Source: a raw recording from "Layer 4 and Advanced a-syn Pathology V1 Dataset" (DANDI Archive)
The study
Mouse primary visual cortex (V1) was injected with alpha-synuclein preformed fibrils, which seed Lewy-like aggregates, and neuronal calcium was imaged in vivo months later: in Scnn1a-Cre:GCaMP8s mice at 3-6 months and in Thy1-jRGECO1a mice at an advanced stage.

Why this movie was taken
It is one of many runs collected to follow V1 activity after injection; it was not chosen for what it shows and may be uneventful. Live Scnn1a-Cre:GCaMP8s mouse 1805, 3 months after injection, 450 µm deep, spontaneous run (no visual stimulus listed). Whether this mouse received fibrils or was a control is not stated. Two-photon GCaMP8s, targeted mainly to layer 4 excitatory neurons, brightens when they fire; it does not label aggregates. Left: fluorescence, fixed contrast. Right: dF/F in the same field against each pixel's 30th percentile in this clip, black 0% to white +72%; fine speckle is noise, embossed edges are motion. Raw frames 675-1274 of 3000 (10 Hz), 4 averaged per frame: 150 frames, 0.4 s apart, 0-59.6 s. Averaging blurs fast events; steadily bright cells stay dark on the right. Rigidly aligned, smoothed; bleaching uncorrected. Scale not recorded; view may be rotated or mirrored.

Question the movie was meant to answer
Which cells, if any, change in calcium signal during this minute without a listed stimulus, when, and are any changes shared between cells?

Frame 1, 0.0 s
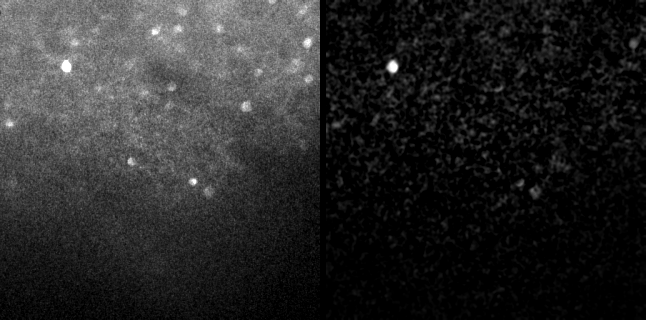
These are mainly layer 4 excitatory neurons of mouse visual cortex, the cells that in V1 receive much of the thalamic input and pass it on, largely to layer 2/3. When such a neuron fires, voltage-gated channels admit calcium, GCaMP8s binds it and brightens, and the signal fades as calcium is pumped out and leaves the sensor. With no listed stimulus, any activity should reflect ongoing thalamic and recurrent cortical drive, which in other work varies with arousal and movement. The minute tests which cells fire, and whether they fire together. Fibril-seeded aggregates could alter excitability, but they are unlabelled here and this mouse's treatment is not stated.

At the start, one neuron is already strongly active: its soma is the brightest in the field and saturates the dF/F scale, so its calcium is well above its own low level, probably from a recent burst of spikes. A dim soma in a close pair is slightly raised, mostly around its rim, as expected if the sensor is excluded from the nucleus; its brighter partner shows only a crescent, which could be motion. Most other visible somata are near baseline, so activity is sparse. Deep, weak signal in the darker half of the field could hide responses there.

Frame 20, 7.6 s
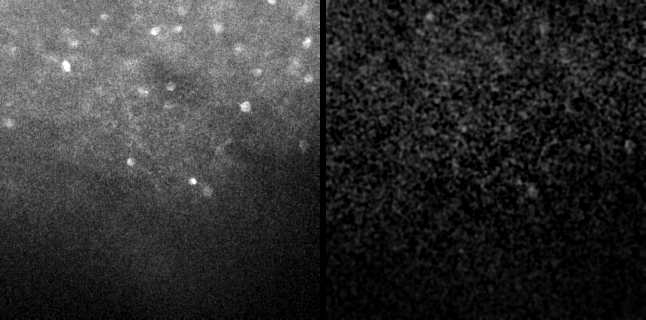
Layer 4 neurons take brief turns that partly overlap, so spontaneous firing here is sparse rather than a field-wide burst. The neuron active at the start stops firing strongly: its dF/F is down to about 20% by 1.6 s and is almost gone by 2.4 s, as expected when calcium is cleared after a burst. Its soma still looks bright because its resting fluorescence is high.

As it fades, two other neurons fire together. A soma near the top peaks at 1.6 s, and a neuron beside the darker half climbs from baseline at 0.8 s to about 55% at 1.6 s, then falls to about 19% by 2.4 s. A thin process lights up with this second cell, probably a dendrite filled with calcium by back-propagating spikes; it leads to a bright spot that could be a branch or a separate cell. One joint event is too little to show shared input.

A lone soma just above the close pair is raised from 1.6 to 6.0 s, suggesting repeated spiking rather than one short burst. At 6.0 s the near-top soma fires again, to about 46%, with weaker rises in a neighbour and at the top edge.

The dim member of the pair fades and is slightly raised again at 7.6 s. Background also rises at 5.2 and 7.6 s and dips at 6.4 s; neuropil activity or small shifts in focal depth could explain this.

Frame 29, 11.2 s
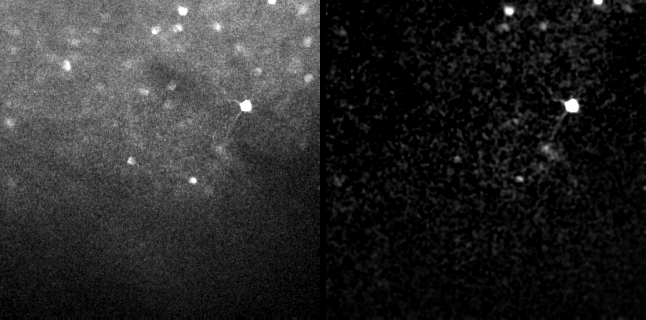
Several layer 4 neurons now fire within about two seconds, the largest shared episode so far. A soma inside the dark patch brightens first, at 8.0-8.4 s, and fades by 9.2 s. The neuron beside the darker half, which fired briefly near 1.6 s, starts to rise by 8.4 s and saturates the dF/F scale from 9.2 to 11.2 s, probably through sustained spiking. Its thin process lights up again from 9.2 to 10.0 s, as expected of a dendrite filled by back-propagating spikes. The spot at the end of the process stays bright to 10.8 s after the process has dimmed, so it could be a separate cell rather than a branch.

A top-edge soma saturates by 9.2 s, and the brighter member of the close pair peaks at 9.6-10.0 s. Near the top, one soma peaks at about 10.0 s and fades, while its neighbour climbs to 10.4 s and stays high, so the cells overlap without following one time course. Most somata stay near baseline, and background falls from its 8.4 s high as these cells rise, which argues against a field-wide brightness change. Common input or recurrent excitation could recruit this subset, but so few episodes cannot separate these from chance.

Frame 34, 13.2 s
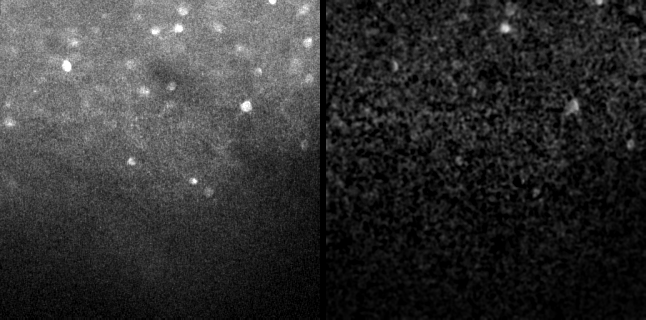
The shared episode breaks up cell by cell, as expected if spiking stops and each neuron clears its own calcium. The neuron beside the darker half stays saturated through 12.0 s, falls at 12.4 s and is only faintly raised by 13.2 s. Its probable dendrite has disappeared by 12.0 s, before the soma recovers; thin processes can clear calcium faster because of their high surface-to-volume ratio, but a small focal shift could also hide it.

The neuron near the top that had stayed high drops by 12.0 s, while the top-edge neuron remains strong to 12.4 s. The soma just below the former brightens at 13.2 s, probably a renewed burst in the cell that peaked near 10 s. These staggered endings suggest that any common drive did not impose one shared time course.

Background dips at 11.6 s and is higher at 12.0 and 12.8-13.2 s; with crescents on bright somata, movement or focus could explain this as well as neuropil activity.

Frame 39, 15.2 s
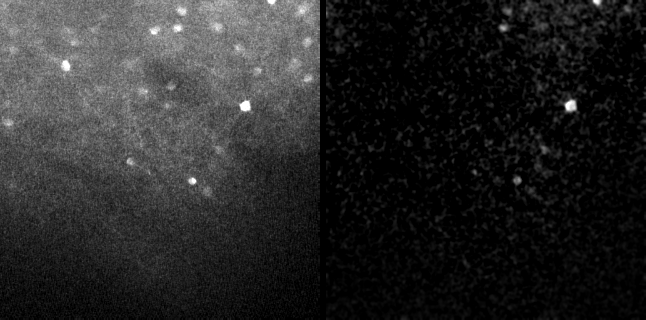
Part of the same layer 4 subset fires again about four seconds after the previous episode, making chance overlap somewhat less likely, though this does not show coupling. The lower near-top soma that was already rising saturates at 13.6 s, as does the neuron beside the darker half. The upper near-top soma reaches about half scale or more with them, while the brighter member of the close pair rises at 14.0 s and peaks around 14.4 s. This staggered order again fits loosely shared thalamic or recurrent drive better than one synchronous volley.

The cells recover separately: the lower near-top soma and the pair member have fallen to about a third of their peaks or less by 15.2 s, but the neuron beside the darker half stays high, probably through continued spiking. The top-edge neuron stays raised throughout, at about 30-46%.

The spot along the probable dendrite appears clearly at 14.4 s, well after the soma. That lag is too long for back-propagation, so a separate cell or a focal shift is plausible. Background falls from 14.8 s while these responses persist, so field brightness does not explain them.

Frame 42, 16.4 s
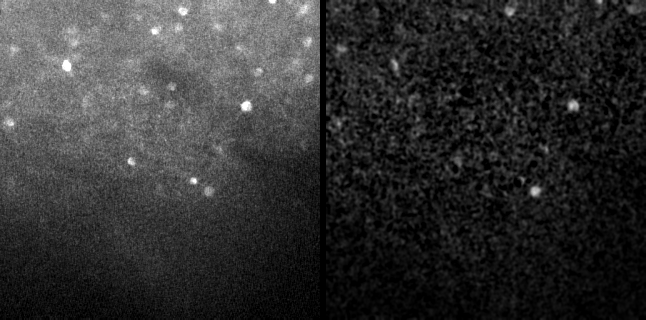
The second episode winds down while a different layer 4 neuron starts to fire. The neuron beside the darker half drops out of saturation by 15.6 s and is only moderately raised at 16.4 s, as expected if its spiking has slowed and calcium is being cleared. The top-edge neuron also fades, and the lower near-top soma returns to baseline by 15.6 s.

The dim member of the close pair is raised from 15.6 s and strongest at 16.4 s, when its whole soma is bright, so new spiking is more likely than motion. Its partner peaked two seconds earlier and now shows only a shrinking crescent, so these neighbours do not share one time course here. The upper near-top soma stays modestly raised, perhaps from weaker firing.

Background rises again and the field shifts slightly. The elongated sliver on the bright soma at the opposite side of the field is therefore probably motion, and weak rises near the upper corners remain uncertain.

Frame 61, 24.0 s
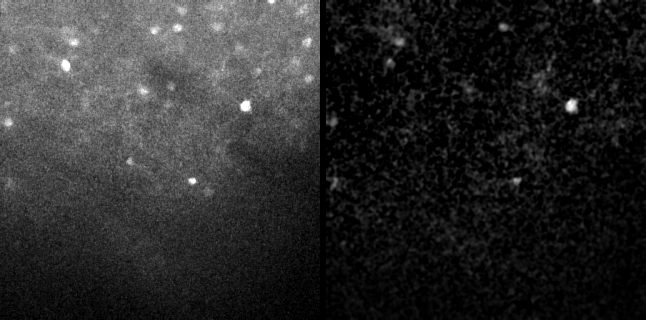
Layer 4 firing gathers into another shared episode, again centred on the neuron beside the darker half. This cell stays partly raised after 16.4 s, dipping to about 25% at 16.8 and 18.0 s, so it probably keeps spiking at a low rate. By 19.6 s it has climbed along with the top-edge neuron, both near-top somata and the brighter pair member; the upper near-top soma jumps from 11% to 69% in 0.4 s. Background stays moderate and steady, so this is not field-wide brightening. The return of nearly the same cells makes chance overlap less likely and favours shared thalamic or recurrent drive.

They again recover separately. The lower near-top soma is quiet by 20.4 s and rises anew by 24.0 s. The pair member fades by 21.2 s and rises again at 22.8 s, and the upper near-top soma stays high to 21.6 s. The neuron beside the darker half holds on longest, at or near saturation from 20.4 to 24.0 s. Its thin process reappears at 21.6-22.0 s, which supports a dendrite; the spot stays dim for most of this long response, so it may be a separate cell.

Outside this group, the dim pair member fades by 17.6 s, the bright soma opposite the dark half rises to about 40% at 18.0 s, and a soma at the field edge on that side peaks at 22.4 s. Diffuse brightening at 21.6 s could be neuropil activity or a focal shift.

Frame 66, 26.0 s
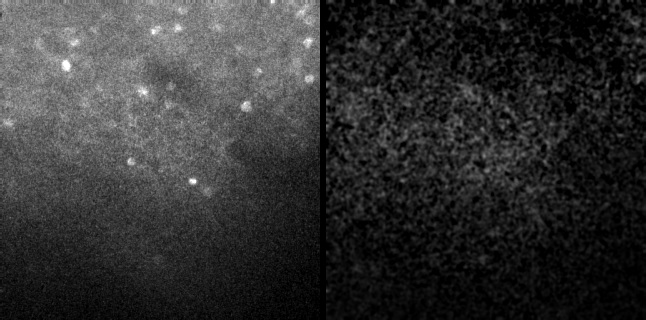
A layer 4 neuron that had shown at most weak rises now fires as the group active before it falls silent, so activity passes to a different cell rather than spreading. The neuron beside the darker half drops to about 30% at 24.4 s and reaches baseline by 25.6 s, consistent with its spiking having stopped. The lower near-top soma peaks at 24.4 s and then fades, while the brighter pair member stays modestly raised to 25.6 s.

The new responder lies mid-field, beside the dark patch. It is clearly up at 24.8 s, saturates at 25.2 s, is down to about 38% at 25.6 s and is back among its surroundings by 26.4-26.8 s. This suggests a brief burst, unlike the prolonged activity beside the darker half. A faint short process next to the soma at 25.2 s is probably a proximal dendrite.

By 26.0 s no soma stands out clearly. Diffuse signal strengthens across the middle of the field while the top darkens; neuropil activity could contribute, and an uneven focal shift is also possible.

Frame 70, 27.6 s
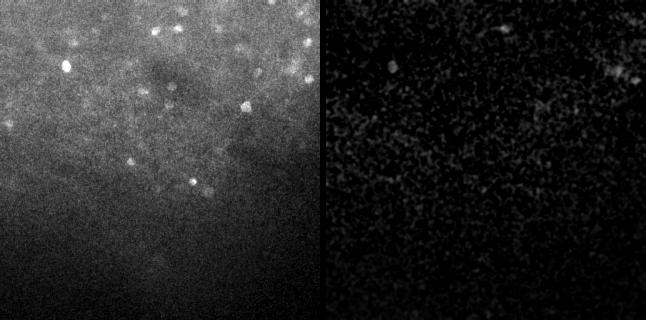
Layer 4 stays mostly quiet, with only modest, scattered rises and no return of the strong firing seen earlier. The bright soma on the side opposite the dark half rises at 27.2 s and holds at 27.6 s. Its whole body is raised, unlike the earlier motion sliver, so weak spiking is plausible. The lower near-top soma also becomes clearer by 27.6 s, as do two somata near the upper corner on the side of the dark half. The neuron beside the dark half and both members of the close pair do not join in.

These rises, of about 15-27%, appear as the diffuse signal falls, so a field-wide brightening does not explain them. A focal shift could still change single weak somata, but the fine texture of the field is no different here from most of the movie, so there is no sign of a large one. The diffuse rise just before could therefore be neuropil activity as well as focus. Late, weak rises are poor evidence of shared input.

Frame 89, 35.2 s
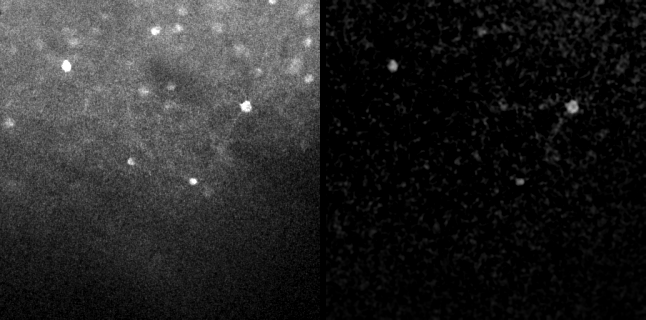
Layer 4 firing resumes as a relay with partial overlap, in cells other than the earlier group. The dim member of the close pair fires first, at about 40% from 29.6 to 30.4 s, and is fading by 31.2 s. It rises again from 31.6 s and peaks at 32.4 s, in step with the bright soma opposite the dark half, which saturates from 31.6 to 32.8 s. A soma at the edge near the upper corner is raised from 28.4 to 32.8 s, overlapping both. Background stays low, so this is not field-wide brightening, and occasional shared input to these separated cells is plausible.

The brighter pair member follows later: it climbs as its partner falls, peaks at 33.2-33.6 s and is still raised at 34.0 s. The pair therefore overlaps near 32.4-32.8 s without sharing one time course. Two small somata in and just below the dark patch rise weakly in the same seconds.

The bright soma bursts a second time at 34.4-34.8 s. The neuron beside the darker half, silent until now in this interval, then fires by 35.2 s, with a rim-weighted soma, as expected if its nucleus excludes the sensor. Its thin process reappears faintly with it, strengthening the dendrite interpretation.

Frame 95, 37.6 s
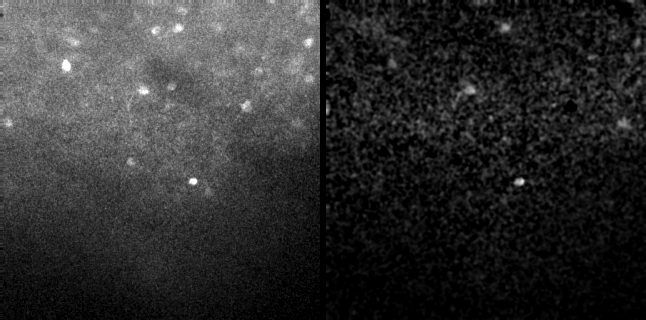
Layer 4 activity passes to the brighter member of the close pair, which fires as the neuron beside the darker half stops. The pair member climbs at 35.6 s, saturates from 36.0 to 36.8 s and is still raised at 37.6 s, so it probably spikes repeatedly. The neuron beside the darker half falls from about 40% at 35.6 s to 10% at 36.0 s. That abrupt drop suggests spiking stopped quickly, since GCaMP8s decays more slowly than its sister sensors (PMC10060165). A soma near the top rises briefly at 35.6 s, and the bright soma opposite the dark half stays weakly raised to 37.6 s. The dim pair member rises only faintly at 36.0-36.4 s, which fits weak shared input, though spillover of light from its partner is possible.

By 37.6 s the mid-field neuron beside the dark patch brightens again with its short process, supporting a proximal dendrite, and the lower near-top soma rises too. Diffuse signal strengthens at the same time, as it did around this neuron's first response, while the soma beside the darker half falls below its surroundings. The fine texture of the field also changes here more than at most times, which suggests a focal shift, so neuropil activity or shared firing remains unproven.

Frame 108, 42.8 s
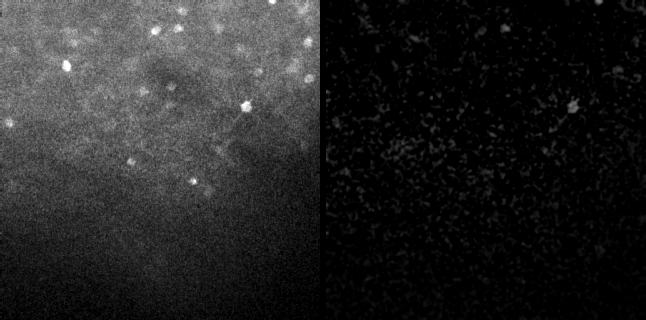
Layer 4 falls largely quiet apart from one brief turn by the soma at the field edge, on the side opposite the dark half, until the neuron beside the darker half fires again. The brighter pair member and the mid-field neuron drop to near baseline by 38.4 s, consistent with spiking having stopped. The field-edge soma rises as they fade, peaks at 38.8 s at the top of the dF/F scale, is still about 50% at 39.2 s and is gone by 40.4 s. Its fluorescence brightens too, so a short burst is likely, though movement could exaggerate a response at the edge.

Diffuse signal outlasts the mid-field response, staying high to 40.0 s, so background alone does not explain that neuron's rise. At 40.0 s the bright soma turns dark in dF/F, again suggesting a focal shift.

By 42.8 s background is low, and the neuron beside the darker half is moderately raised with its thin process. That repeated pairing further supports a dendrite, and probably weaker spiking than before. A top-edge soma rises slightly alongside it, too little to show coupling.

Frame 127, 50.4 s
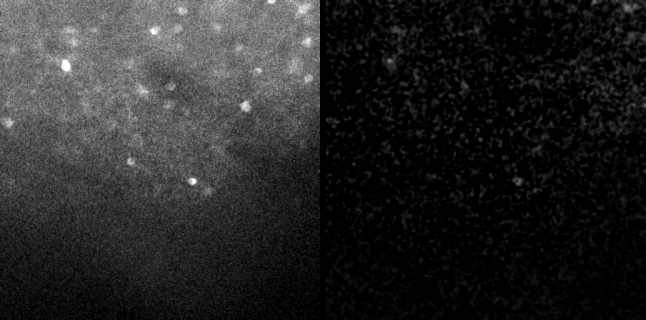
Layer 4 goes from a short overlap of three neurons to a brief, loosely shared episode. At 43.2 s the neuron beside the darker half peaks, and a soma near the field edge above it brightens in the same frame. The first falls by 44.0 s, but its neighbour stays at about 40-48% to 44.8 s and fades by 46.8 s, so it probably keeps spiking. The top-edge neuron is raised too, most strongly at 45.6 s.

The mid-field neuron beside the dark patch then leads the next episode. It rises at 46.8 s together with the upper near-top soma and saturates from 47.2 to 48.4 s, with its short process. The neuron beside the darker half joins only at 48.0 s and stays raised to 49.6 s, while the brighter pair member peaks at 49.6 s without its dim partner. All are near baseline by 50.4 s except a faint, rim-weighted rise in that pair member, so both recruitment and recovery run cell by cell.

Diffuse signal is low at 47.2-47.6 s, when the mid-field soma is strongest, which makes real spiking in it more convincing than in its earlier responses. Common input could recruit this recurring but changing subset, though recurrent excitation or chance overlap remains possible.

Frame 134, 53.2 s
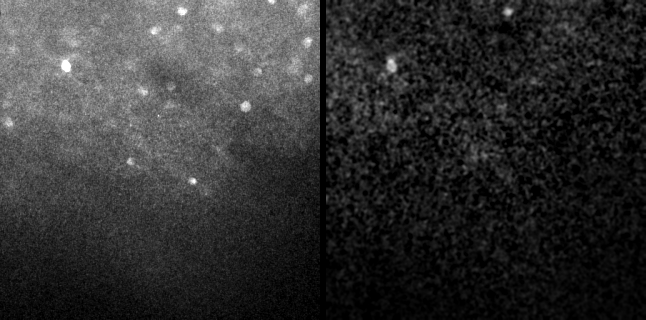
A small, shifting part of layer 4 fires again after the lull, led this time by the upper near-top soma. This neuron is at baseline at 51.2 s, saturates at 52.0-52.4 s, then fades through 53.2 s, as expected from a strong burst followed by calcium clearance. The neuron beside the darker half is moderately raised at 52.0-52.8 s, and the top-edge neuron is briefly raised at 52.0 s. Both members of the close pair stay quiet, so recruitment again varies from one episode to the next. Background is low at 52.0-52.4 s, so these responses are not field-wide brightening; loosely shared drive fits, but chance overlap remains possible.

The bright soma on the side opposite the dark half is raised at 51.2 s, before that group, and has faded by 52.4 s, which suggests brief spiking. Its second rise at 53.2 s is less certain: the whole field brightens while the cell beside the darker half loses contrast, so a focal shift or neuropil activity could contribute.

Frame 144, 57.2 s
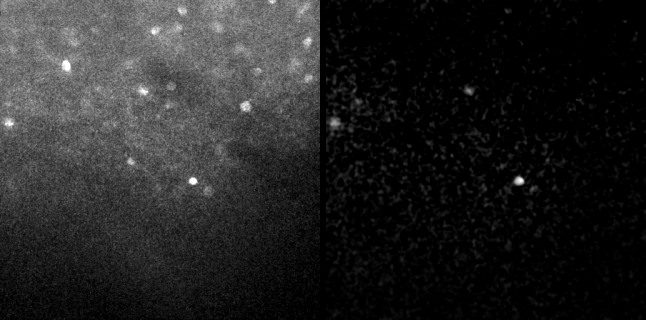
Layer 4 firing now runs as a relay across at least four neurons, with only partial overlap. The bright soma opposite the dark half saturates at 54.0-54.4 s while background is low, so its uncertain rise at 53.2 s was probably the start of real spiking; it is back near baseline by 55.2 s.

As it recovers, the mid-field neuron beside the dark patch and the brighter pair member rise together at 55.2 s. The upper near-top soma then saturates at 56.0 s, about four seconds after its last burst, and is weak by 57.2 s. The pair member fades at 56.0 s but saturates at 57.2 s, suggesting a second burst, with at most a faint rise in its dim partner. The field-edge soma active near 39 s is also raised then.

Diffuse signal strengthens at 56.0-56.4 s and collapses by 57.2 s, yet the mid-field neuron stays raised throughout, favouring true spiking. Shared drive may bias when these cells fire, but their changing order argues against a fixed synchronous group.

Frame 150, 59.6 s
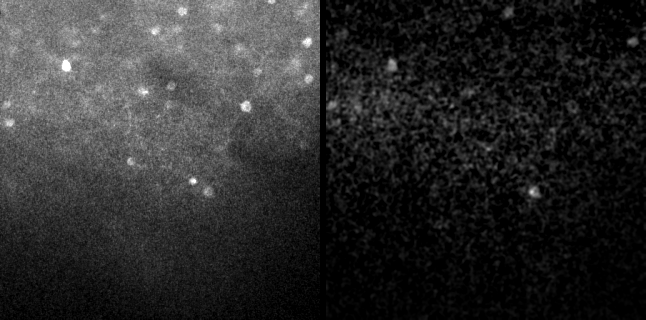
Layer 4 ends the minute as it began, with a few neurons firing in overlapping turns. The bright soma opposite the dark half rises at 58.0 s, about four seconds after its last burst, and saturates at 58.4 s. It stays strong through 58.8 s and is fading by 59.6 s, so several spikes followed by calcium clearance are likely. The mid-field neuron and the brighter pair member have stopped by 58.0 s, and the field-edge soma fades soon after.

The dim pair member rises with the bright soma, is strongest at 58.8 s and stays raised to the end, as it did with the same cell near 32 s. A soma near the upper corner is weakly raised with them. The brighter pair member shows only a faint rise, and this reversal of roles makes light spillover a poor explanation.

Diffuse signal climbs from 58.4 s while the bright soma decays, so the two differ in source; neuropil or focus remains possible. Across the minute, the neuron beside the darker half, the top-edge neuron and both near-top somata tended to rise together (correlations with the first about 0.5-0.74, beyond time-shifted controls), while the bright soma went with the dim pair member (0.54) and against the top-edge neuron (-0.48). That fits shared drive to loose subsets, without proving it or revealing any effect of fibrils.

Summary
Layer 4 excitatory neurons receive thalamic input and excite one another. When they spike, calcium enters and GCaMP8s brightens, and the signal fades as calcium is cleared. Here a changing minority of visible cells fired in overlapping turns. The bright soma opposite the dark half was active at 0 s and quiet by 2.4 s, as a near-top soma and the neuron beside the darker half fired together at 1.6 s. That neuron then led three larger episodes with the top-edge and near-top somata and the brighter pair member, at 9.2-11.2, 13.6-15.2 and from 19.6 s, and was itself near saturation from 20.4 to 24.0 s. Firing was weak near 26-28 s. From 29 to 35 s activity belonged mainly to other cells: the dim pair member, a corner soma and the bright soma, followed by the brighter pair member. After a lull around 40 s, a loose group led by the mid-field neuron fired at 46.8-49.6 s, followed by a relay from 51 s to the end. Recovery was usually cell by cell. Diffuse signal also changed by up to about 10% either way; neuropil activity and focal shifts both remain possible.

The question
The movie answers this partly. It clearly shows which cells had large changes and when: the neuron beside the darker half (1.6, 9.2-12.0, 13.6-15.2, 20.4-24.0, more weakly near 35, 43 and 48-49.6 s), the bright soma opposite the dark half (0-0.8, 31.6-32.8, 34.4-34.8, 51.2-51.6, 53.2-54.4 and 58.0-58.8 s), the brighter pair member (9.6, 14.4, 19.6, 33.2-33.6, 36.0-37.2 and 57.2 s), the dim one (16.4, 30, 32.4 and 58.8 s), the mid-field neuron (25.2 and 47.2-48.4 s), the upper near-top soma (10.4-11.2, 19.6, 52.0 and 56.0 s), the lower one (1.6, 10.0 and 13.6-14.4 s), the top-edge neuron (9.2-12.0 s) and a field-edge soma (38.8 s). Some changes are shared: the neuron beside the darker half correlates with the top-edge neuron (0.74) and with the two near-top somata (0.56 and 0.50), more than with time-shifted copies of their traces. Membership and order still varied, and one minute cannot separate common input from coupling. Weak rises near 27.6 s and diffuse changes remain uncertain. Spike counts and fibril effects cannot be read.

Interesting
1. The two members of the close pair were driven separately. The brighter one fired nearly alone at 36.0-36.8 s, they only overlapped near 32.4-32.8 s, and the dim one dominated at 58.8-59.6 s; their signals are uncorrelated over the minute (about 0). Neighbours in layer 4 need not share drive. I am fairly sure of this; spillover-corrected correlations across all 3000 frames would test it.

2. A thin process repeatedly brightened with the neuron beside the darker half (1.6, 9.2-10.0, 21.6-22.0, 35.2, 42.8 and 48.4 s). It is probably a dendrite filled by back-propagating spikes. The spot along it often rose too, but late at 14.4 s, longer than the process near 10.8 s and hardly at all in most of the long response after 20 s, so it may be another cell. A z-stack and faster imaging would show continuity and timing.

3. Two loose groups seemed to take opposite phases. The bright soma rose and fell with the dim pair member (0.54) and a corner soma (0.58), and opposite to the top-edge neuron (-0.48) and the neuron beside the darker half (-0.38). Slow shifts in arousal or network state could switch between subsets, but confidence is moderate: a small depth shift could add to it, and few episodes were seen. Repeating the correlations over the full run, with pupil, locomotion and depth recorded, would test it. A recurrence after about four seconds appeared in the two near-top somata but not in the other strong cells.

